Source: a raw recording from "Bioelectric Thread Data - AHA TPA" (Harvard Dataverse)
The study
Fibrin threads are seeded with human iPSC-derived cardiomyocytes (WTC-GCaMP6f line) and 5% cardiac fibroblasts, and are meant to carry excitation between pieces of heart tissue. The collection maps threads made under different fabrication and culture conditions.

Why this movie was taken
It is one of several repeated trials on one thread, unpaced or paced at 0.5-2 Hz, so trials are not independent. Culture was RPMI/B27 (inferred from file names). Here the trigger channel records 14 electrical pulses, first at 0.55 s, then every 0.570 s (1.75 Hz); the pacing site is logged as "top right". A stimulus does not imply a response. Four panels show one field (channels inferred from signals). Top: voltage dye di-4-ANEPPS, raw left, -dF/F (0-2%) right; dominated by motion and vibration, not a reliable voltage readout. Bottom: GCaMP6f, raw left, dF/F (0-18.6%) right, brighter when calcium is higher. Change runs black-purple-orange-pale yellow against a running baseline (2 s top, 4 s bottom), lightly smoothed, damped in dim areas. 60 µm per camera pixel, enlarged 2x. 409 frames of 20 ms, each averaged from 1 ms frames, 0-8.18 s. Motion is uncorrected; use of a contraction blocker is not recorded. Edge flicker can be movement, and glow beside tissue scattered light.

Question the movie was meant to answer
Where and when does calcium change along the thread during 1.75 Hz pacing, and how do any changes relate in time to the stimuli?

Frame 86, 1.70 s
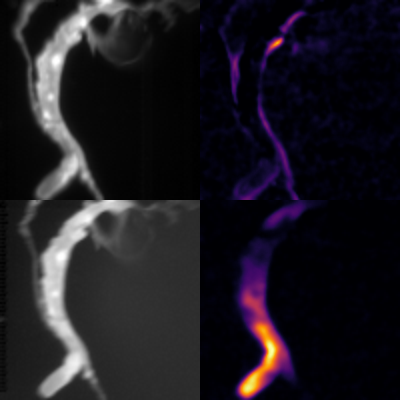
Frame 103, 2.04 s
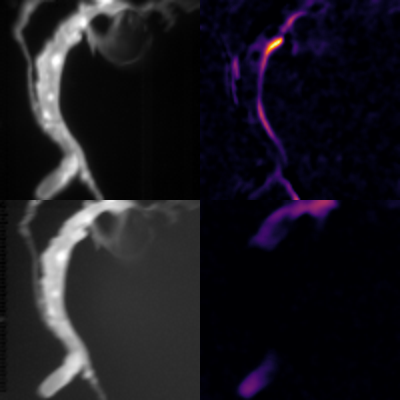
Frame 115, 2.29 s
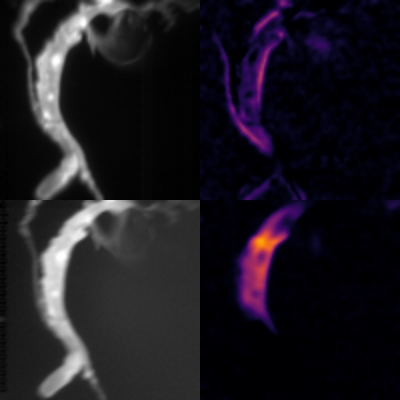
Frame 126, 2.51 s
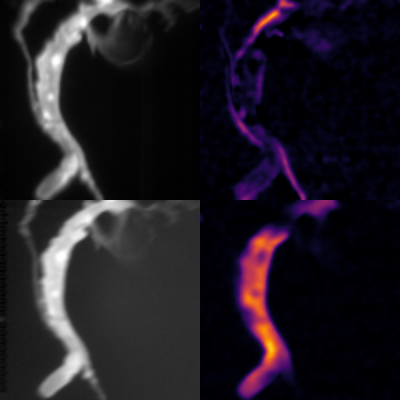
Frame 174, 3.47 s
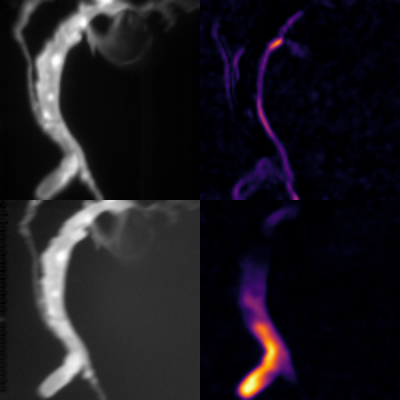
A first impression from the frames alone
Successive blocked fronts die closer to the shoulder before one finally crosses. Seen: the isolated strip signal of the blocked beats extends further each time, at 1.70, then 3.47, then 4.97-5.13 s. The notes measure stopping points about 1.2, 0.6 and 0.4 mm short. Inference: block is graded, with refractory tissue retreating cycle by cycle, and the stopping distance forecasts the switch to one-to-one. Three events from one recording are few, and fading body signal makes the last endpoint hard to place.

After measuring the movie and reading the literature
Blocked heart-muscle waves reach farther before conduction resumes
In one thread of human heart cells paced slightly too fast, waves that failed at a weak strip got farther on later failures, in both recordings that showed failures, before every wave got through.

The forecast and the cause remain untested: there are five blocked beats, in two trials of one thread, without readable voltage or any perturbation.

What is seen: at 1.75 Hz an upstroke follows every recorded stimulus near the top of the thread. Early on, one wave crosses the thin strip above the shoulder, the next crosses late, and the third dies there. The failures differ. In raw fluorescence without the running baseline, the furthest upstroke in main is near 1.9, 2.1-2.3 and 2.3 mm; in the sibling, 2.0 and 2.3-2.4 mm. Three of three successive pairs advance by this measure. The first step holds in 48 of 48 settings in each trial, in odd and even frames, and in a decay-tolerant bump test.

The later step is weaker. It exists once, spans one or two camera pixels, ties in 4 of 48 settings, and disappears as a distance in the bump test, where only the signal at 2.4 mm grows. The inner edge of the main strip shows no advance, perhaps because the neighbouring flap's falling signal masks it. The reader's distances and frames need correcting.

After the last failure, conduction looks one-to-one for the rest of each recording: five consecutive stimuli (5.11-7.39 s) in main and eight (3.40-7.39 s) in 014 gave upstrokes at 3.5 mm. This is short, and 014 also conducted the two beats before its first failure. No block was seen at 1.6 Hz, 0.5 Hz or unpaced.

Averaging, display or excerpting is unlikely to produce the first step; smoothing and strip width do alter the second. No forward blur model was run and motion was not corrected.

Cause (inference): the second wave's delay shortens in both trials, so the third wave reaches 1.7 mm after a longer interval. But farther upstream the second and third blocked events have equal intervals, one steepest-rise series reverses, and a blocked and a crossing beat overlap within 2 ms. So the longer interval explains the first step best. A shorter refractory wake, or a growing graded response at a fixed site, is not excluded. "Refractory tissue retreating" is possible but not shown.

An enlarged first beat in main hints at an earlier, more proximal failure before recording (inference, not counted).

The nearest opened work models later impulses catching slowed ones (PMC4267181); human iPSC sheets block near a geometric step (PMC6610482). What is left as new is the advancing stop in this thread: an example of a known kind.

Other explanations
1) Fading body signal moves the net-rise endpoint. It affects the second step: the bump test puts second and third stops both at 2.4 mm. It does not explain the first step (2.0-2.1 to 2.4-2.5 mm, both trials). About 0.05 for the first step, 0.3 for the second.

2) Scatter or optical blur from the upstream wave. Against: upstream amplitude at 1.2 mm is flat, and the bump at 2.3 mm comes about 0.18 s after that at 1.2 mm, not with it. Blur could spread a local change near 2 mm; no forward blur model was run. About 0.05.

3) Motion. Raw top-camera change <0.3%, r between -0.24 and 0.04. Uncorrected motion in the GCaMP camera is not directly excluded. About 0.03.

4) Fixed block near 2.0-2.4 mm with a graded or electrotonic response that grows. For: dF/dt declines smoothly along the strip; third-event change is mainly in bump size. Not excluded, about 0.3; could coexist.

5) Shorter refractory wake in the shoulder. For: transient duration at 2.6 mm after the second beat 0.354, 0.342, 0.330, 0.318 s in main. Against: 014 gives 0.330, 0.332, 0.322 s. About 0.35 as main driver.

6) Fluctuating lateral path rather than a retreating edge. For: the inner edge in main shows no advance. That edge is next to the flap, whose signal is falling (slope -0.21 to -0.24 per s in main), which may mask a rise there. About 0.1.

7) Missed capture. Against: an upstroke follows every recorded stimulus near the top in both trials.

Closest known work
Nearest opened: PMC4267181 (passages), model of double premature impulses in infarcted myocardium. Same: an impulse faster than the slowed one ahead loses local coupling interval with distance; block occurs at heterogeneities. Here the interval falls from 0.548 s at 1.0 mm to 0.472 s at 1.8 mm in the first blocked event. Differs: simulation, imposed S2/S3, no series of stopping points in the passages read.

PMC6610482 (passages): human iPSC atrial-like sheets with a narrow-to-wide transition. Same: pacing-rate-dependent delay, 2:1 and regional block near the step. Differs: sheets, voltage, 4-7 Hz; no group-by-group shift of the block site in the passages read.

PMC8485820 (opening only): clinical intra-His 3:2 and 4:3 Wenckebach. PMC4585316 (opening only): slow conduction in mixed strands.

Left as new: the advance of the stopping point in this engineered thread, in 2 of 2 trials with block. It is an example, not a new mechanism.

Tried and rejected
Running-baseline display as the source: rejected with raw GCaMP. Frame averaging: odd and even frames agree. Endpoint flags for the last two stimuli in a check are truncation by the end of the movie. The windowed rise in a check did not follow the moving front past 1.6 mm, where it reads near zero; the script then crashed, so its distal values are not used as evidence. Time since the second beat's upstroke at 2.6 mm does not predict reach: 0.364, 0.342, 0.350, then 0.372 s. Not run: forward blur model, motion correction, independent preparation, perturbation; movie 001 (unpaced) was not opened.

